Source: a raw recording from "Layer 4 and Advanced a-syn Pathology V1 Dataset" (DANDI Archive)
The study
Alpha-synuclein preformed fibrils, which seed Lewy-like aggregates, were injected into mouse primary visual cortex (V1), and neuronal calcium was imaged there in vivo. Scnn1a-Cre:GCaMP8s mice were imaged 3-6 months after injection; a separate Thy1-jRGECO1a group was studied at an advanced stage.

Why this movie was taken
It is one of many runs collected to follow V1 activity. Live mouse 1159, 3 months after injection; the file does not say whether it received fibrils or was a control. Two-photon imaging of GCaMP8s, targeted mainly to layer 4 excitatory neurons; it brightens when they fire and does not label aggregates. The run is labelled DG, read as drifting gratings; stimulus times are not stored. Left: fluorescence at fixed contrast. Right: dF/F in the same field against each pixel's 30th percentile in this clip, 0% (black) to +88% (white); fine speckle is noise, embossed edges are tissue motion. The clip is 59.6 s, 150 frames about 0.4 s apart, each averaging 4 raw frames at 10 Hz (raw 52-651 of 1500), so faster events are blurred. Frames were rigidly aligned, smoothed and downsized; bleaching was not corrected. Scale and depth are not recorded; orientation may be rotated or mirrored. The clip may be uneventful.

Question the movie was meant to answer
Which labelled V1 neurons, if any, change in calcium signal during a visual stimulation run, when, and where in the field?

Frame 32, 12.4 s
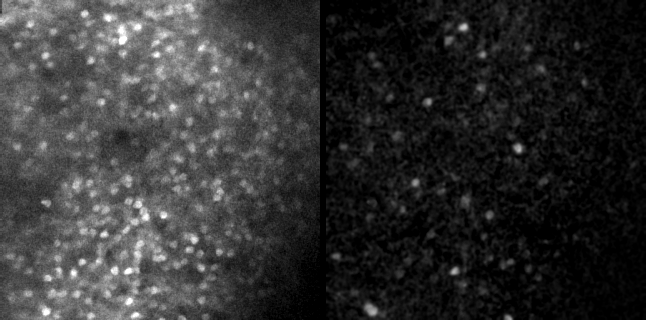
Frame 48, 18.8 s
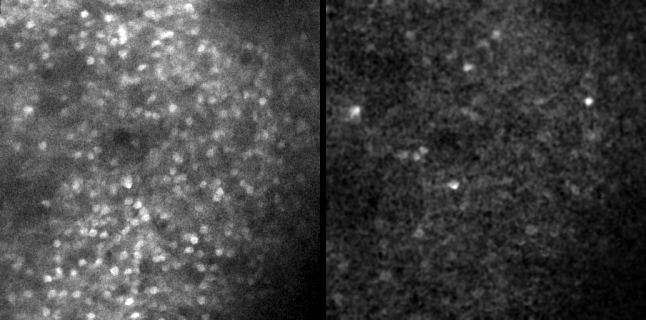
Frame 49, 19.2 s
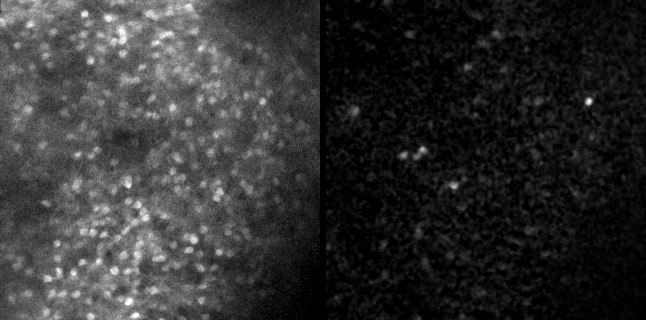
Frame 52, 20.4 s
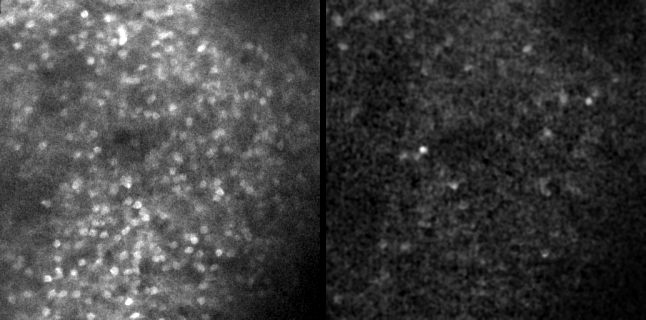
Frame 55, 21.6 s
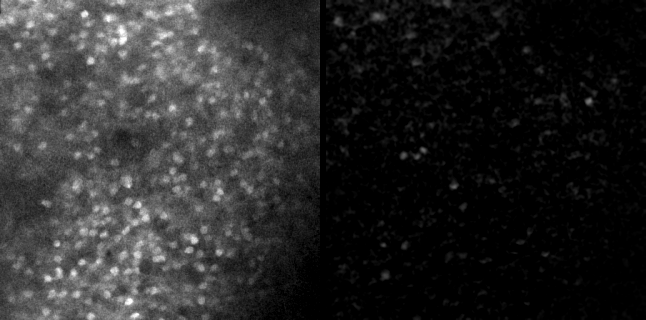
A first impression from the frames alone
A dispersed group of neurons active at about 10-13 s partly re-forms at about 37-41 s. Matched by eye, several positions lit at 9.6-13.6 s light again at 37.2-40.8 s: an upper-tissue soma to the flank side (10.0-13.6 s, then 38.8-39.2 s), a top-margin soma (11.6-13.6 s, then 38.8-39.2 s), the lower-cluster site of the adjoining pair (9.6-11.6 s, then 37.2-39.2 s), a bottom-margin site (12.4-13.6 s, then 37.2-39.2 s), more weakly a soma above the dark patch (11.6-12.4 s, then 37.2 s), and a top-corner soma (11.6 s, then 40.8 s). The notes treat the later responders as a new set. The shared gap is near 28-29 s, and the sparse-flank neuron of 18.8-21.6 s returns at 48.8-49.2 s after a similar gap. My inference is that a cycling grating sequence could re-recruit similarly tuned cells, with weaker second responses from adaptation or signal loss. Spontaneous reactivation of an ensemble could do the same. Counter-evidence: the strong responders of 3-8 s do not clearly return at 31-36 s, and some of these cells also fire at other times (the bottom-margin site at 23.6 s, the top-corner soma from 50.8 s).

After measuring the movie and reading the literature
Some visual-cortex neurons light up together twice
In a one-minute recording of mouse visual cortex, 19 of 102 nerve cells active at 10-13 seconds were active again at 37-41 seconds, where about 12 would be expected by chance, but the recording cannot show what brought them back.

The tests that would name a cause (stimulus alignment, behaviour, the full 150 s run, the same cells in a spontaneous run) could not be run, and one that was run came out weak: leaving out field-wide bright frames leaves the cell overlap at p=0.43, 0.06, 0.06 and 0.08 by the 1-frame rule, though 0.008 by the 2-frame rule.

Neurons in V1 respond in overlapping groups, and a group can return when a similar image returns or when the cortex re-enters a similar state. The first reader proposed that a scattered group active at 10-13 s partly re-formed at 37-41 s.

That much is seen. Of 488 segmented somata, 102 were active in the first episode and 30 in the second, 19 in both where 11.8 are expected (matched p=0.003). The population patterns correlate at 0.33, still hold without the named cells and after removal of neuropil and motion, and in quiet frames alone (0.21). No window elsewhere resembles the first episode as well (at most 0.03). Footprints agree within 1.5 px at all six named sites. The rarity is moderate: 0.7% of intact window pairs, 1.6% after regression and 4-5% in quiet frames, are as alike.

The return is modest. Under a fifth of the first group comes back, weaker in 14 of 19 and in no fixed order, after 25-29 s. The first group overlaps the 3-8 s set, which the second does not. The brightest upper soma at 38.8 s is a newcomer.

The cause is untested. A fixed 28 s cycle is poorly supported: one pair of windows carries it, 40 s is at least as strong, and 0 of 5 other movies show it. A randomised grating order fits, and so does ongoing or arousal-linked activity: recurrences at other lags pass the same liberal test in 4 of 5 other movies, including both spontaneous runs. A bright epoch at 23 s carries a different pattern, which argues against brightening alone, but a focus shift is not excluded. Frame averaging blurs order but cannot create a return 27 s later; the 60 s excerpt leaves one repeat. Injection status is unknown, so nothing bears on synuclein.

Partial recurrence of V1 groups is well described in layer 2/3 (PMC8376248; PMC11015011). No paper on this dataset was found. What remains is one ordinary further instance in a recording targeted mainly to layer 4.

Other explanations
1. Fixed grating cycle near 28 s. For: lag z 4.3; one flank cell repeats at 19.2 and 48.8 s with 0.5 px centroid distance. Against: one window pair carries it, 40 s is at least as strong, lags scatter over 25-29 s. About 10%, inside the 40% for visual drive.
2. Ongoing or arousal state. For: field-wide brightening in both episodes; A shares cells with 3-8 s; similar recurrences in 2 of 2 spontaneous runs. Against: the bright 23 s epoch differs. Behaviour was not recorded, so untested. About 40%.
3. Focus change, motion or neuropil bleed. For: overlap is no longer significant in most bright-frame exclusions. Against: residual shift at most 0.5 px, frame correlation 0.93-0.98, survival of regression. A z shift cannot be excluded. About 12%.
4. Chance similarity of active cells. For: up to 5% of intact window pairs match the quiet-frame r. Against: matched overlap p=0.0004-0.08. About 8%.
5. Alpha-synuclein effect: untestable; injection status unknown.
Processing: frames average 4 raw frames (0.4 s), which blurs order within an episode and could merge cells that fired apart, but cannot make the same cells light 27 s later. A 30th-percentile baseline inside the clip sets amplitudes, not timing. Rigid 2D alignment leaves z shifts. Taking 60 s of 150 s leaves a single repeat, so periodicity cannot be tested. A single focal plane means cells above or below may add light.

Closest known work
Nearest: PMC8376248 (opened, passages): ensembles in mouse V1 layer 2/3 recur within and across sessions in spontaneous and evoked activity, beyond shuffles. Same: partial re-formation of co-active groups. Differs: layer 2/3, known stimulus times, many repeats. Left as new: only one further instance, in a recording targeted mainly to layer 4, without a known cause.
PMC11015011 (opened, passages): groups in V1 layer 2/3 recur with drifting gratings in random order; on average 47% of the activated group respond during the preferred orientation. Same: incomplete recurrence. Differs: layer 2/3, known stimuli.
PMC7018721 (opened, passages): V1 response patterns to one natural image vary across trials while a few cells stay reliable. Differs: natural images.
PMC8643497 (opened, passages): striatal fibril seeding raises activity and whisking-associated correlation in somatosensory layer 2/3. Differs: region, layer, no recurrence analysis.
PMC6971207 (not opened; abstract opening only): longitudinal layer 4 V1 imaging with repeated phase-reversing gratings; concerns plasticity.

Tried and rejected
Regular 28 s schedule: excess vanishes when either window is omitted, 40 s is at least as strong, and none of 5 other movies shows 28 s. Same-order replay: Spearman 0.22, p=0.37. Spatial clustering of the 19: median pair distance 141 px, null 123-184. Global brightening as sole cause: argued against, not excluded. Same-field comparison across runs of mouse 1159: could not be registered. Known non-returning cell (152,150) behaved as expected: 1.45 at 3-8 s, 0.08 in the 32-36.8 s window.
Needed and not possible here: full 1500-frame lag test, stimulus alignment, behaviour regression, z-motion check, same-cell comparison with the spontaneous run.

